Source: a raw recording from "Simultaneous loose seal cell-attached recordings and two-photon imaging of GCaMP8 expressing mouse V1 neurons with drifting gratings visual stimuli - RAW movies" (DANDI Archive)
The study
The authors tested jGCaMP8 calcium sensors in layer 2/3 of mouse primary visual cortex. Neurons expressed a sensor after AAV injection (synapsin promoter). In lightly anaesthetized mice, a field was imaged while a loose-seal pipette recorded the action potentials of one neuron and full-field gratings drifting in eight directions were shown to the opposite eye.

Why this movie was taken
It is one of many such recordings, collected to compare fluorescence with spikes recorded from the same cell. Cell bodies and neuropil express jGCaMP8f (brighter when calcium rises), about 115 µm deep. Top panel: fluorescence, fixed contrast. Bottom panel: dF/F of the same field against each pixel's 25th percentile in the clip, black -13.1%, white +77.7%. The recorded cell, a putative pyramidal neuron, is about 45% from the left and 41% from the top of each panel. Pixels are 0.39 µm. The 201 frames cover 0-32.79 s; each averages 20 raw frames taken at 122 Hz (about 0.16 s), so faster changes are blurred. Images are lightly smoothed, with no motion or bleaching correction. Gratings (1 Hz): 180° 1.8-3.8 s, 315° 5.8-7.8, 225° 9.8-11.8, 225° 13.8-15.8, 135° 17.8-19.8, 270° 21.8-23.8, 45° 25.8-27.8, 270° 29.8-31.8.

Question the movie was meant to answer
Does fluorescence change in the recorded cell, other cells or neuropil, and how does any change relate in time to the gratings and to the recorded cell's action potentials?

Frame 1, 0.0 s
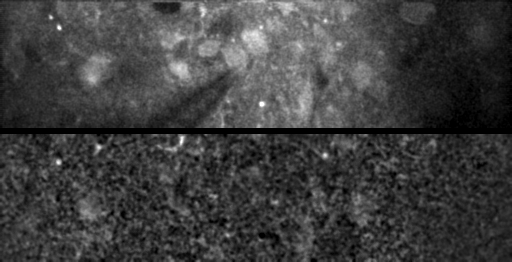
The field is a slice of layer 2/3 in mouse visual cortex, with neuron cell bodies embedded in neuropil, the felt of dendrites and axons that connects them. When a neuron fires, voltage-gated channels admit calcium, which binds jGCaMP8f and brightens it; pumps and buffers then restore the resting level. Synaptic calcium entry can also brighten dendrites without a somatic spike. Many neurons in this area prefer particular edge orientations or directions, so the gratings should recruit different subsets, while the pipette gives the recorded cell's true spike times.

That cell sits in a central cluster of labelled somata, at the tip of a dark wedge that is probably the pipette displacing or shadowing tissue. The dark oval at the upper edge is probably a vessel.

No grating is on yet, so any activity now is spontaneous. The recorded soma is visible from resting sensor fluorescence but does not stand out in dF/F, giving no sign of a recent burst. A short bright arc near the upper edge follows the vessel's rim, so it more likely reports a slightly displaced or narrowed vessel than a calcium-filled dendrite or axon. Somata on either side of the cluster are slightly raised. The bright or dark puncta in dF/F could reflect small tissue shifts of very bright spots, so they are weak evidence for calcium.

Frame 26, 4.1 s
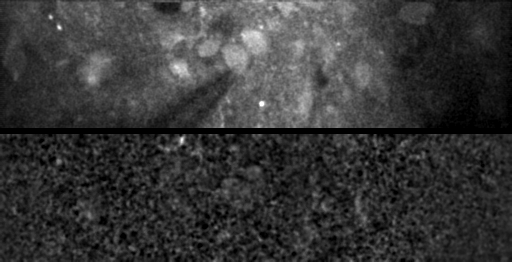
Two neighbouring neurons fire in turn during the 180° grating. The neuron just beyond the recorded cell, away from the pipette, goes first: its soma starts to brighten at 2.6 s, peaks about 35% above rest at 2.8 s and has lost most of that by 3.0 s, probably a short burst. A thin process leaving it brightens too, as expected if spikes open calcium channels in the proximal dendrite.

The recorded neuron bursts next. The pipette registers two spikes at 3.2 s, which leave no clear mark on the soma, then six at about 3.6 s, and at 3.8 s the soma flares as a complete rim about 40% above rest around a less bright centre, about 25%. This suits calcium entering through the membrane and filling the cytoplasm first. By 3.9 s both are near 11%, so jGCaMP8f releases its calcium within a frame or two. The faint glow at 4.1 s is the tail of this burst. Each cell stays low while the other flashes, so spillover explains neither.

The neuropil also lifts, by about 7% from 2.1 to 2.6 s, and stays up until the grating ends. The grating may have driven all three signals, but one presentation cannot exclude spontaneous activity.

Two short neurite segments brighten briefly at 0.7 s, before any grating.

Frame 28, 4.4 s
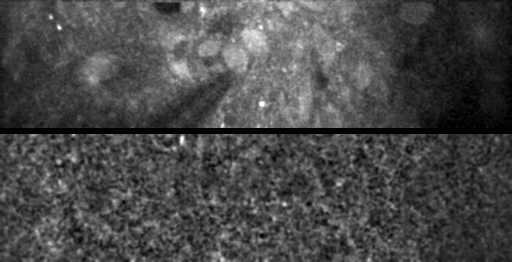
The neuropil now brightens diffusely, about half a second after the 180° grating ended, while no cell body flashes. In dF/F the felt between somata lifts by about 11% between 4.1 and 4.4 s, most clearly on the pipette side and through the centre. Many axons and dendrites taking up calcium together would produce this: perhaps a response to grating offset, or a spontaneous wave of shared synaptic input. In other work on this layer, neuropil signals are highly coherent across the field and more so under light anaesthesia (PMC5519560). One occurrence cannot separate the two causes.

The recorded soma shows no new rise of its own. What is left of its burst at 3.6 s fades into the brightening felt by 4.4 s, and the pipette registers no spikes in this interval, so the wave reaches its surroundings without yet making it fire.

Movement explains little of the wave: the bright puncta that act as fixed landmarks keep their width and position through it, and a broad, even lift is not what a sideways shift produces.

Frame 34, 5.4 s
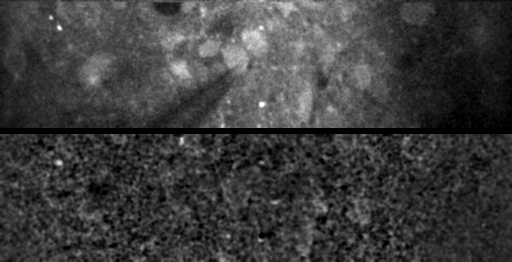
The recorded neuron fires again, about 0.8 s after the 180° grating ended and with no stimulus on: the pipette registers three spikes at 4.6 s. In the same frame its soma brightens as a nearly complete rim around a little-changed centre, the pattern expected when calcium enters through the membrane and fills the thin cytoplasmic shell before the nucleus. Tissue movement would more likely brighten one edge and darken the other. At 4.8 s the rim is no brighter but the centre has caught up, as if calcium had reached the nucleus, and by 4.9 s the cell is barely distinguishable from its surroundings. The rise above the felt is about 10%, well below the flare that followed six spikes, so the signal grows with spike number.

At 5.1 s a long curved neurite in the dim tissue far from the pipette lights along its visible length, then is gone by 5.2 s, probably an axon or dendrite carrying a spike.

The neuropil is high at 4.4 and again at 4.9–5.1 s, then falls by 5.4 s. The spikes come on this raised background, so spontaneous network input could have helped trigger them, though a late offset response remains possible. A soma beyond the cluster stays modestly raised, too steadily to call spiking.

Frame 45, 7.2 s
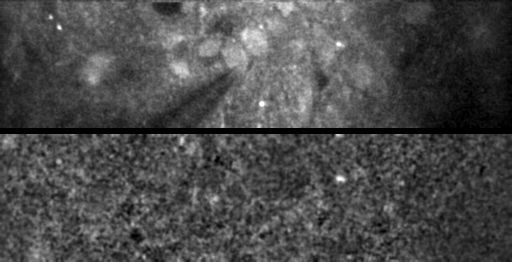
The neuropil takes up calcium diffusely about 1 s into the 315° grating, while the recorded neuron gives no optical sign of firing and the pipette registers no spikes. The felt stays dark in dF/F through grating onset and is still low at 6.6 s, starts to lift at 6.7 s and has risen about 12% by 7.2 s. Many axons and dendrites are probably active together, driven by the grating or by a spontaneous wave. The long delay and the similar rise at 4.4 s with no grating on keep the second explanation open. The recorded soma brightens only as much as the felt around it, so its change here is background, not its own calcium.

Local signals open the wave. A patch near the large pipette-side soma brightens at 6.7 s, and a second patch at the field's edge on that side peaks at 6.9 s and is lower but still raised at 7.2 s; both are probably clumps of strongly active neurites. A bright punctum beyond the cluster appears at 7.2 s, possibly an active bouton, spine or dendrite cut across.

The modestly raised soma beyond the cluster sinks slowly into the brighter felt, which suits slow drift better than spiking.

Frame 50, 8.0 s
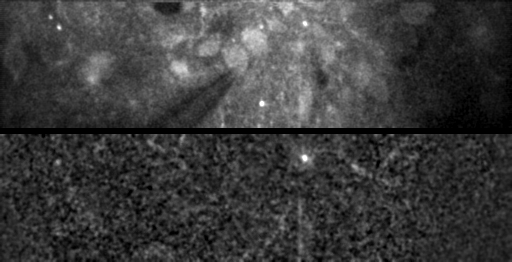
Two neurons other than the recorded one probably fire late in the 315° grating. A soma at the upper edge beyond the cluster brightens fairly uniformly at 7.4 s, dims at 7.5 s and is nearly at rest by 7.7 s, brief enough for one or a few spikes. Beside the pipette shadow, at the opposite edge, a soma-sized arc appears faintly at 7.5 s, peaks at 7.7 s and largely fades by 8.0 s. It is probably the cytoplasmic rim of a cell cut by the field's edge, though a curved dendrite is possible. One presentation cannot show that either prefers this direction.

The recorded soma stays near background and the pipette registers no spikes. The neuropil's calcium peaks at 7.4 s and falls from about 7.5 s, before grating offset at 7.8 s, so its rise did not last as long as the stimulus.

The bright punctum peaks at 7.4 s and fades over the next two frames, while another appears closer to the upper edge and a straight neurite emerges at 8.0 s. Other bright spots stay constant meanwhile, so brief local calcium in single boutons, spines or processes explains these better than tissue movement.

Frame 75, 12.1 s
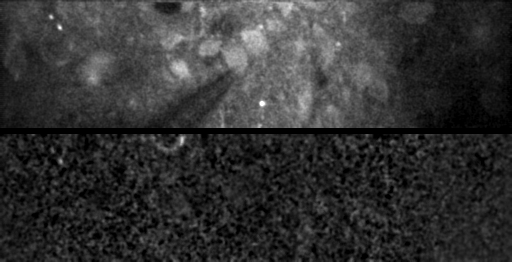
Several neurons fire around the first 225° grating. A soma at the upper edge is bright from 9.7 to 9.8 s, before and just at onset, so its start is spontaneous. At 10.0 s, 0.2 s after onset, an oval soma at the border of the dim tissue and a round one at the far corner both light as rims, the corner cell strongly, about 70%, and the oval one weakly, about 17%. Both have faded by 10.5 s, as expected after one or a few spikes.

A second, weaker round of activity follows one grating cycle later. At 11.0–11.1 s the neuropil lifts about 7–8% as a brief diffuse wave, the oval soma rises again by about as much as before, and the upper-edge and corner cells brighten too. The 1 s spacing matches the 1 Hz drift, so grating drive is plausible, but two events could also be spontaneous waves that happen to be this far apart.

The recorded soma shows no selective rise and the pipette registers no spikes, so neither round recruits it.

The punctum and straight neurite seen at 8.0 s are gone by 8.2 s, fitting brief local calcium.

At 12.1 s the rim of the probable vessel brightens in dF/F. Slight movement or narrowing, letting labelled tissue replace dark lumen, explains this better than neuronal calcium.

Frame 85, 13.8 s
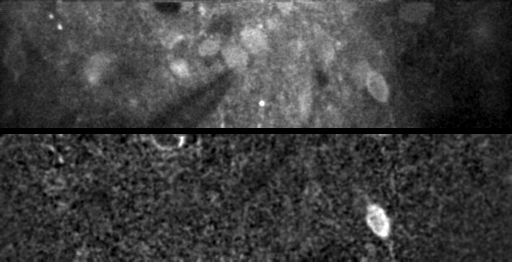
The oval neuron at the border of the dim tissue, on the far side of the cluster from the pipette, fires strongly around the onset of the second 225° grating, probably in a burst. Its soma is at rest at 13.4 s and very bright by 13.8 s, with a rim brighter than its centre, about 63% against 49%. Spike-driven calcium entering through the membrane would fill the cytoplasm first and reach the nuclear region slightly later. Thin processes leading from both ends brighten faintly, probably proximal dendrites sharing the calcium entry. Because cortical responses lag a stimulus and this signal is already large at onset, spontaneous firing is more likely than a grating response, though a fast onset response is not excluded.

The same cell brightened weakly at 10.0 and 11.0 s, during the first 225° grating, so it is now much more active than then.

The recorded soma stays at background and the pipette registers no spikes. The neuropil is quiet through 13.4 s, then lifts slightly by 13.8 s, perhaps the start of broader input.

The vessel rim stays bright throughout, which supports displacement or narrowing over a calcium transient.

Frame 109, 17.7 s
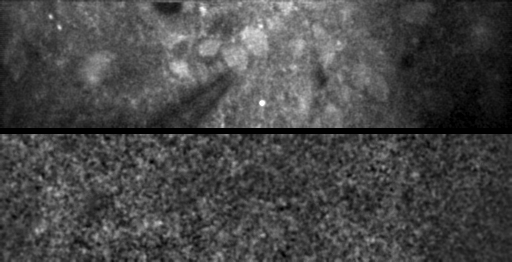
The oval neuron fires in three separate bouts around the second 225° grating, then clears its calcium. Its soma falls from the first peak at 13.8 s to about 14% by 14.3 s, jumps back to 50% at 14.4 s, and climbs to its largest level at 15.1–15.3 s, about 140%, with thin processes lit at both ends. It is close to rest by 17.1 s. The second and third bouts fall inside the stimulus, and the cell also fired weakly during the first 225° grating, so some drive by this direction is plausible; the very different strengths, and bouts 0.7 s apart rather than 1 s, still leave room for spontaneous bursting.

At each jump the rim leads; as calcium falls the centre outlasts it. After 15.3 s the rim decays with a time constant near 0.3 s and the centre nearer 0.5 s, so the nuclear region probably loses calcium more slowly.

The recorded neuron fires two spikes at 14.5 s and one at 17.3 s by the pipette, yet its soma shows no selective rise: so few spikes are invisible at this sampling.

A soma at the upper edge flashes at 16.9 s, after offset, probably spontaneously. The neuropil makes small brief rises at 14.6, 15.2 and 15.9 s and lifts more strongly at 17.7 s, just before the 135° grating, favouring spontaneous network input.

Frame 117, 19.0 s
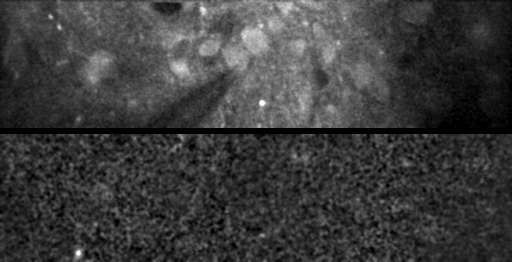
The neuropil's calcium wave peaks almost exactly as the 135° grating starts, then clears while the stimulus continues. The felt is already raised at 17.7 s, is brightest at 17.9 s, about 17% up and 0.1 s after onset, declines by 18.2 s and is low from 18.5 s. Because it began before the grating and peaked too soon for most cortical response delays, spontaneous network input is the likelier source. Small patches flare with it on the pipette side and beside the vessel, probably groups of strongly active axons or dendrites. A large soma on the pipette side stays darker than the surrounding felt in dF/F, so the wave is mainly in processes.

The recorded soma again shows no selective rise and the pipette registers no spikes: even this strong wave does not make it fire.

A round soma in the dim tissue lights weakly as a rim at 18.7 s, about 0.9 s after onset, and fades by 19.0 s, probably one or a few spikes.

A punctum beyond the cluster brightens at 18.4 s and fades by 18.9 s; another appears abruptly at 19.0 s near the pipette-side edge. Local calcium in a bouton, spine or cut dendrite could explain both.

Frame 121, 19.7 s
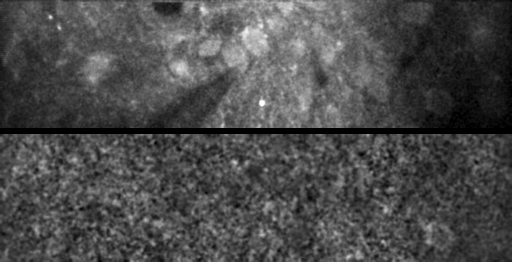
The oval neuron and the round neuron in the dim tissue, both on the far side of the cluster from the pipette, probably fire late in the 135° grating, about 1.7 s after onset. At 19.5 s the oval cell brightens by about 26%, far less than in its bursts, and the round one by about 44%. Both light mainly as a rim, as expected for calcium entering the cytoplasm. The oval cell fades by 19.7 s while the round one is dimmer but still visible, fitting one or a few spikes each. They may share input, but one coincidence cannot show it. For the round cell this is a second, stronger event, 0.8 s after its first.

The neuropil stays low until 19.3 s, then lifts diffusely through 19.7 s, strongest on the pipette side. It was falling rather than rising one grating cycle earlier, so it is not simply following the 1 Hz drift; another spontaneous wave is likely, though a late response is possible. The recorded soma shows no selective rise, and the pipette registers no spikes.

The pipette-side punctum vanished by 19.2 s after a single bright frame, fitting a brief local calcium signal.

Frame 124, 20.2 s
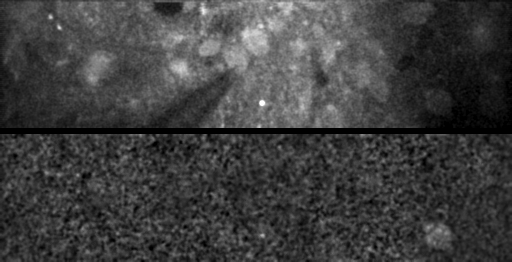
The round neuron in the dim tissue fires again, more strongly than at 19.5 s, just as the 135° grating ends. Its cytoplasmic rim, partly faded at 19.7 s, flares to about twice its resting brightness at 19.8 s, has lost a third of that by 20.0 s and nearly two thirds by 20.2 s, as expected if a few spikes or a short burst admit calcium through the membrane and jGCaMP8f releases it quickly. The rim is brightest on the side facing the cluster, and a corner there stays bright at 20.0 s, perhaps the base of a dendrite.

By 20.2 s the soma glows weakly and its centre slightly outshines the rim. The nuclear region probably holds some sensor and loses calcium more slowly than the shell, as in the oval neuron. Because firing began before offset, a pure offset response is unlikely; late grating drive or spontaneous input remains possible.

The neuropil clears its diffuse calcium over the same interval, so this cell's signal is its own. The recorded neuron fires one spike at 19.8 s by the pipette, while the felt is still raised, but its soma does not rise clearly above its surroundings: a single spike is lost in the background here.

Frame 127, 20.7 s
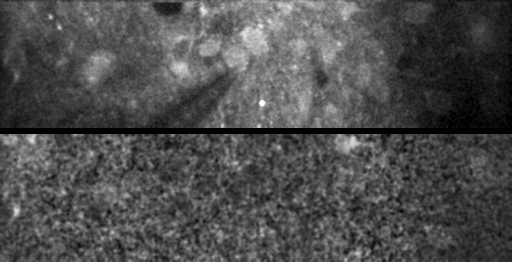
The neuropil takes up calcium again, about 0.9 s after the 135° grating ended and with no stimulus on. The felt is low through 20.3 s, begins lifting at 20.5 s and is about 14% up by 20.7 s, most on the pipette side. Spontaneous input is likeliest. The recorded neuron fires one spike at 20.5 s by the pipette, just as this wave begins, so the same input may have reached it; its soma brightens only with the felt, so the spike could not have been read from fluorescence.

Near the pipette-side edge, a bulb-like spot with a thin tail lights abruptly at 20.3 s, peaks at 20.5 s and dims by 20.7 s. It adjoins a faint ring-shaped soma and may be the base of its dendrite, but that soma barely brightens, so local calcium in another neurite remains possible.

A soma at the edge near the pipette shaft's side flashes weakly at 20.3 s; another at the opposite edge, beyond the cluster, rises from 20.5 to 20.7 s, probably firing. The round neuron finishes clearing its calcium.

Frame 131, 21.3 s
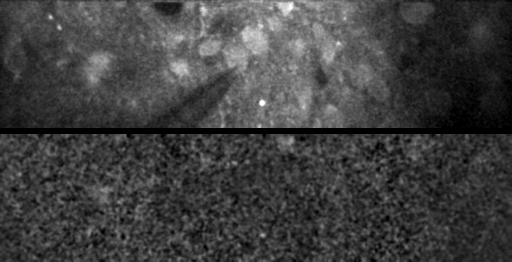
Two neurons at the upper edge beyond the cluster probably fire one after the other, with no grating on. The first, already bright at 20.7 s, stays lit at 20.8 s with a thin process beside it, then dims at 21.0 s and is gone by 21.1 s. The second, in the dim tissue farther out, lights as a rim at 20.8 s, is strongest at 21.0 s and is nearly at rest by 21.1 s. Its rim fits spike-driven calcium in the cytoplasm around a nucleus, although movement could sharpen its outline.

The neuropil stays raised through 21.0 s, then clears sharply by 21.1 s and is low at 21.3 s. Both cells may therefore have been recruited by the same spontaneous input, but the overlap cannot prove it.

The pipette-side tailed spot is gone by 20.8 s. A neurite near the vessel brightens briefly at 21.1 s. At 21.3 s a third edge soma is modestly raised, from either spiking or focal drift. The recorded soma shows no selective rise.

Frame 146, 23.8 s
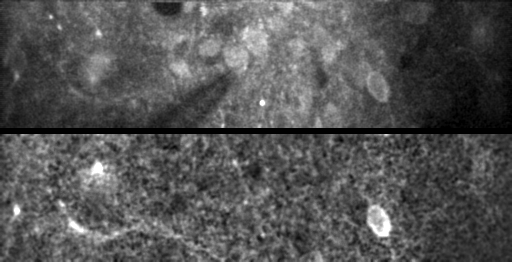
The oval neuron at the border of the dim tissue fires again, probably in a burst, late in the 270° grating. It is near rest at 23.3 s and about 60% up by 23.8 s, its cytoplasmic rim outshining the nuclear region. It also fired around the second 225° grating, so either drive by both directions or spontaneous bursting is possible.

The neuropil stays low through 22.8 s, lifts at 23.0 s and is broadly raised, about 18%, by 23.8 s. On the pipette side a long curved neurite lights along its visible length, probably a spiking axon or dendrite. As the rise precedes offset, it is not a pure offset response; late drive or a spontaneous wave fits.

The recorded neuron fires on this wave: the pipette registers one spike at 23.0 s and four at 23.5–23.7 s. Its soma is at most about 7% above the felt at 23.8 s, too little to be sure of without the pipette; spread-out spikes evidently leave far less signal than the tight six-spike burst.

An upper-edge soma flashes at 21.5 s and again at 21.8–22.0 s, starting before the grating. The pipette-side tailed spot flashes at 21.8 s and returns from 23.1 s, and a punctum beside the large soma flashes at 22.0, 23.4 and 23.8 s. Such repeats at fixed places suit local calcium signals. A wedge at the tissue edge flares at 23.3 s.

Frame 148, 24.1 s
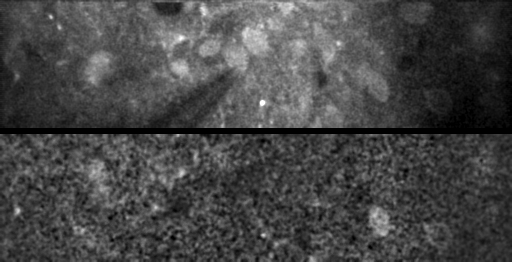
The oval neuron clears calcium from its burst as the 270° grating ends. Its rim outshines the centre at 23.8 s, about 68% against 46%; both are near 58% at 23.9 s, and by 24.1 s the centre is slightly the brighter in a dimmer glow. As in its earlier bursts, the nuclear region probably loses calcium more slowly than the surrounding shell. Without a new rise, firing has probably slowed or stopped.

The long curved neurite dims along its length at 23.9 s and leaves only faint traces by 24.1 s, fitting a brief spike-driven calcium signal. The neuropil's broad rise subsides over the same interval, from about 18 to 9%.

The punctum near the large soma is still intense at 23.9 s and mostly faded by 24.1 s. It has flashed three times since 22.0 s in the same place, while other bright spots stay constant, so repeated calcium entry in a bouton, spine or dendrite cut across fits better than movement. At 24.1 s neurites between the vessel and the cluster start to brighten, and the round neuron in the dim tissue reappears faintly, too weakly to call firing.

The recorded soma returns to the level of the felt, and the pipette registers no new spikes.

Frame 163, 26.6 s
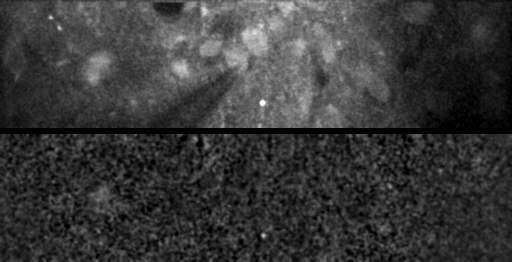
The network gives two more broad waves after the 270° grating, then falls quiet in the first second of the 45° grating. The neuropil is about 14% up at 24.4 s and 11% at 25.2 s, both with no stimulus on, so spontaneous input is the likely source. The recorded neuron fires one spike at 24.3 s by the pipette, on the first wave, without its soma rising clearly above the felt.

Neurites beside the vessel and a patch next to the cluster light at 24.1–24.4 s. A compact patch at the pipette-side corner is bright from 24.3 s, strongest at 24.6 s and gone by 24.9 s. It could be part of a soma cut by the field's edge or a thick dendrite. The oval neuron, still glowing at 24.1 s, falls back to about 11% by 24.8 s, so its burst has ended.

At 25.2 s a curved neurite below the large pipette-side soma lights strongly, visible even in raw fluorescence, and has faded by 25.7 s. It follows the same path as the one at 23.8 s, so one axon or dendrite is probably active repeatedly.

After onset at 25.8 s the felt rises only slightly, to about 7%, and is low by 26.6 s, so no broad early response is evident. The large soma swells in brightness over a second or more, too slowly for brief firing; drift is likelier.

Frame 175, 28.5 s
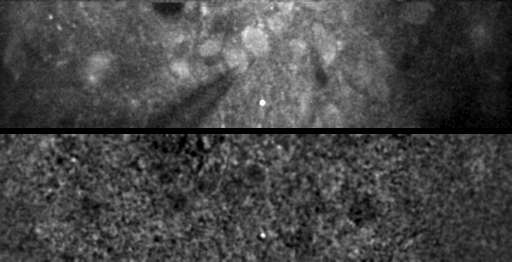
The circuit stays largely quiet through the 45° grating, then the neuropil takes up calcium broadly after it ends. Apart from a slight, unsustained lift at 26.9 s, the felt is low in dF/F through 28.2 s. By 28.5 s, about 0.7 s after offset, it is diffusely raised by about 9%, mostly on the pipette side. Similar rises followed the 180° and 135° gratings, so an offset response remains possible, but waves at other phases, including before a grating, favour spontaneous network input.

The recorded neuron fires two spikes at 26.9 s by the pipette, about 1.1 s into the grating and together with that slight lift of the felt. Its soma shows no selective rise, so a pair of spikes goes unseen. In the same frame the oval neuron brightens by about 10% and is back within one frame, far below its bursts; one or two spikes, or the shared lift, could cause it.

The recorded neuron's neighbour and other somata look darker than the felt at 28.5 s, suggesting that axons and dendrites carry most of this calcium without widespread somatic firing. The large pipette-side soma's modest elevation fades slowly, fitting drift.

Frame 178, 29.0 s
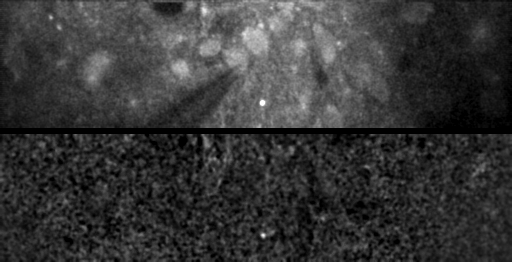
The neuropil clears the calcium from its post-grating wave, with no stimulus on. The felt is still broadly raised in dF/F at 28.7 s, falls clearly by 28.9 s, including on the pipette side, and is low by 29.0 s. The wave therefore lasted only a few tenths of a second at high level. Such a fall suits synchronous input ending while pumps and buffers remove calcium and jGCaMP8f releases it.

Somata regain contrast as the felt around them dims, and the dark patches over the recorded neuron's neighbour and other cells become less distinct. Fixed bright spots keep their size throughout, so the somata mainly stood out less because the surrounding processes were brighter, rather than because the focal plane moved. This agrees with a wave carried mostly by axons and dendrites.

Thin processes between the vessel and the cluster remain faintly outlined in dF/F, too steadily for calcium; slow tissue drift explains them better. A faint soma-sized patch far out in the dim tissue stays slightly raised, also too steadily to call firing. The recorded soma shows no selective rise, and the pipette registers no spikes.

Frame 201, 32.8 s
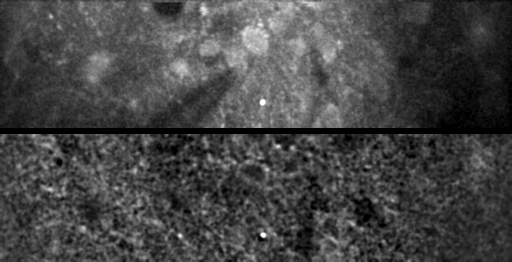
A neuron beyond the cluster probably fires once during the final 270° grating, and the neuropil takes up calcium broadly about 1 s after it ends. At 31.0 s, 1.2 s after onset, a soma near the tissue edge brightens by about 33% over its whole outline, with a thin process at its tip; it is weaker at 31.1 s and gone by 31.3 s, as expected for one or a few spikes. The felt rises only slightly during the stimulus, to about 5% at 31.0 s, is low again at 32.1 s and is clearly raised by 32.8 s, most on the pipette side. Spontaneous network input fits this late rise best, with an offset response possible. Tissue movement also contributes now, since the fine structure of the field shifts over the last second or two.

The oval neuron stays at rest throughout, unlike during the first 270° grating. This argues against consistent drive by that direction.

A wedge at the tissue edge brightens at 30.3 s, and a punctum beside a soma, the same one that flashed at 7.4 s, lights at 30.8 s, probably local calcium signals. The large pipette-side soma brightens on one side and darkens on the other, which suggests movement over spiking.

The recorded soma shows no selective rise, and the pipette registers no spikes.

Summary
Layer 2/3 neurons admit calcium through voltage-gated channels when they spike; jGCaMP8f brightens, then dims as pumps and buffers restore rest. Here activity was sparse and brief. The recorded cell's neighbour flashed at 2.8 s, and the recorded neuron flared at 3.8 s, late in the 180° grating, after a six-spike burst, then more weakly at 4.6–4.8 s, after three spikes with no grating on. Each time calcium lit the rim of its soma before or more strongly than the centre. The oval neuron was most active: weakly at 10.0 and 11.0 s, in three bouts at 13.8, 14.4 and 15.1–15.3 s, weakly at 19.5 s and strongly at 23.8 s. The round neuron in the dim tissue fired at 18.7, 19.5 and, most strongly, 19.8 s, and several edge somata flashed once or a few times. Single neurites and puncta lit separately, some repeatedly at the same place. The neuropil took up calcium in diffuse waves (peaks near 4.4–5.0, 7.4, 11.0, 17.9, 19.7, 20.8, 23.8, 24.4, 25.2 and 28.5 s, and rising at 32.8 s), most of which cleared within about a second. Slow drift altered some structures, mainly the vessel rim and the last two seconds, but did not make the waves.

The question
Largely answered for this cell, though not for tuning. The pipette recorded 24 spikes in 11 groups. Six spikes at about 3.6 s raised the soma's rim about 40%, and three at 4.6 s raised the soma about 10% above the surrounding felt. Four spikes spread over 23.5–23.7 s gave at most about 7%, which is not safely above noise, and the groups of one or two (3.2, 14.5, 17.3, 19.8, 20.5, 23.0, 24.3, 26.9 s) were not distinguishable. So fluorescence here reports tight bursts and misses isolated spikes; poor detection of one or two spikes is also reported for GCaMP6 under population imaging (PMC8060029). Seventeen of the 24 spikes fell within gratings, eight of them in the single 180° presentation, but one of two 225° and one of two 270° presentations evoked none. Other cells and the neuropil also changed clearly. The oval neuron responded in both 225° presentations, very unequally, but in only one of two 270° presentations. Neuropil was scarcely higher during gratings than between them (means 4.3% and 3.3%), and its waves came before, during and after stimuli. With at most two trials per direction, tuning cannot be judged.

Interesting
1. In the recorded, oval and round neurons the rim of the soma leads at the rise and the centre outlasts it in the fall. In the oval neuron after 15.3 s the rim decays with a time constant near 0.3 s and the centre near 0.5 s. Nuclear calcium probably lags cytoplasmic calcium; in hippocampal neurons calcium crosses the nuclear envelope freely (PMC1950097), so diffusion and the lack of surface pumps could suffice. Confident in the pattern, moderately in the cause, since sensor kinetics could differ between compartments. Test: image nuclear-targeted and nuclear-excluded sensors together.

2. The recorded neuron's spikes tended to fall on neuropil waves: the felt away from the cell was higher at its spikes than for all but 0.3% of time-shifted versions of the spike train (2.4% when nearby groups are merged). Yet the strong waves at 7.4 and 17.9 s brought no spikes, and two other recordings showed no such link. Waves may be shared network input that raises firing probability without ensuring it; neuropil is known to be highly coherent under light anaesthesia (PMC5519560). Moderately confident in this clip, low confidence in generality. Test: many more minutes per cell with local field potential or membrane potential, plus blank trials.

3. A long curved neurite lit at 23.8 s and again along the same path at 25.2 s, without an obvious parent soma. It could be a spiking axon or a local dendritic event. Fairly confident it is one process, low confidence in which kind. Test: sparse labelling with volumetric imaging to trace it to its soma.

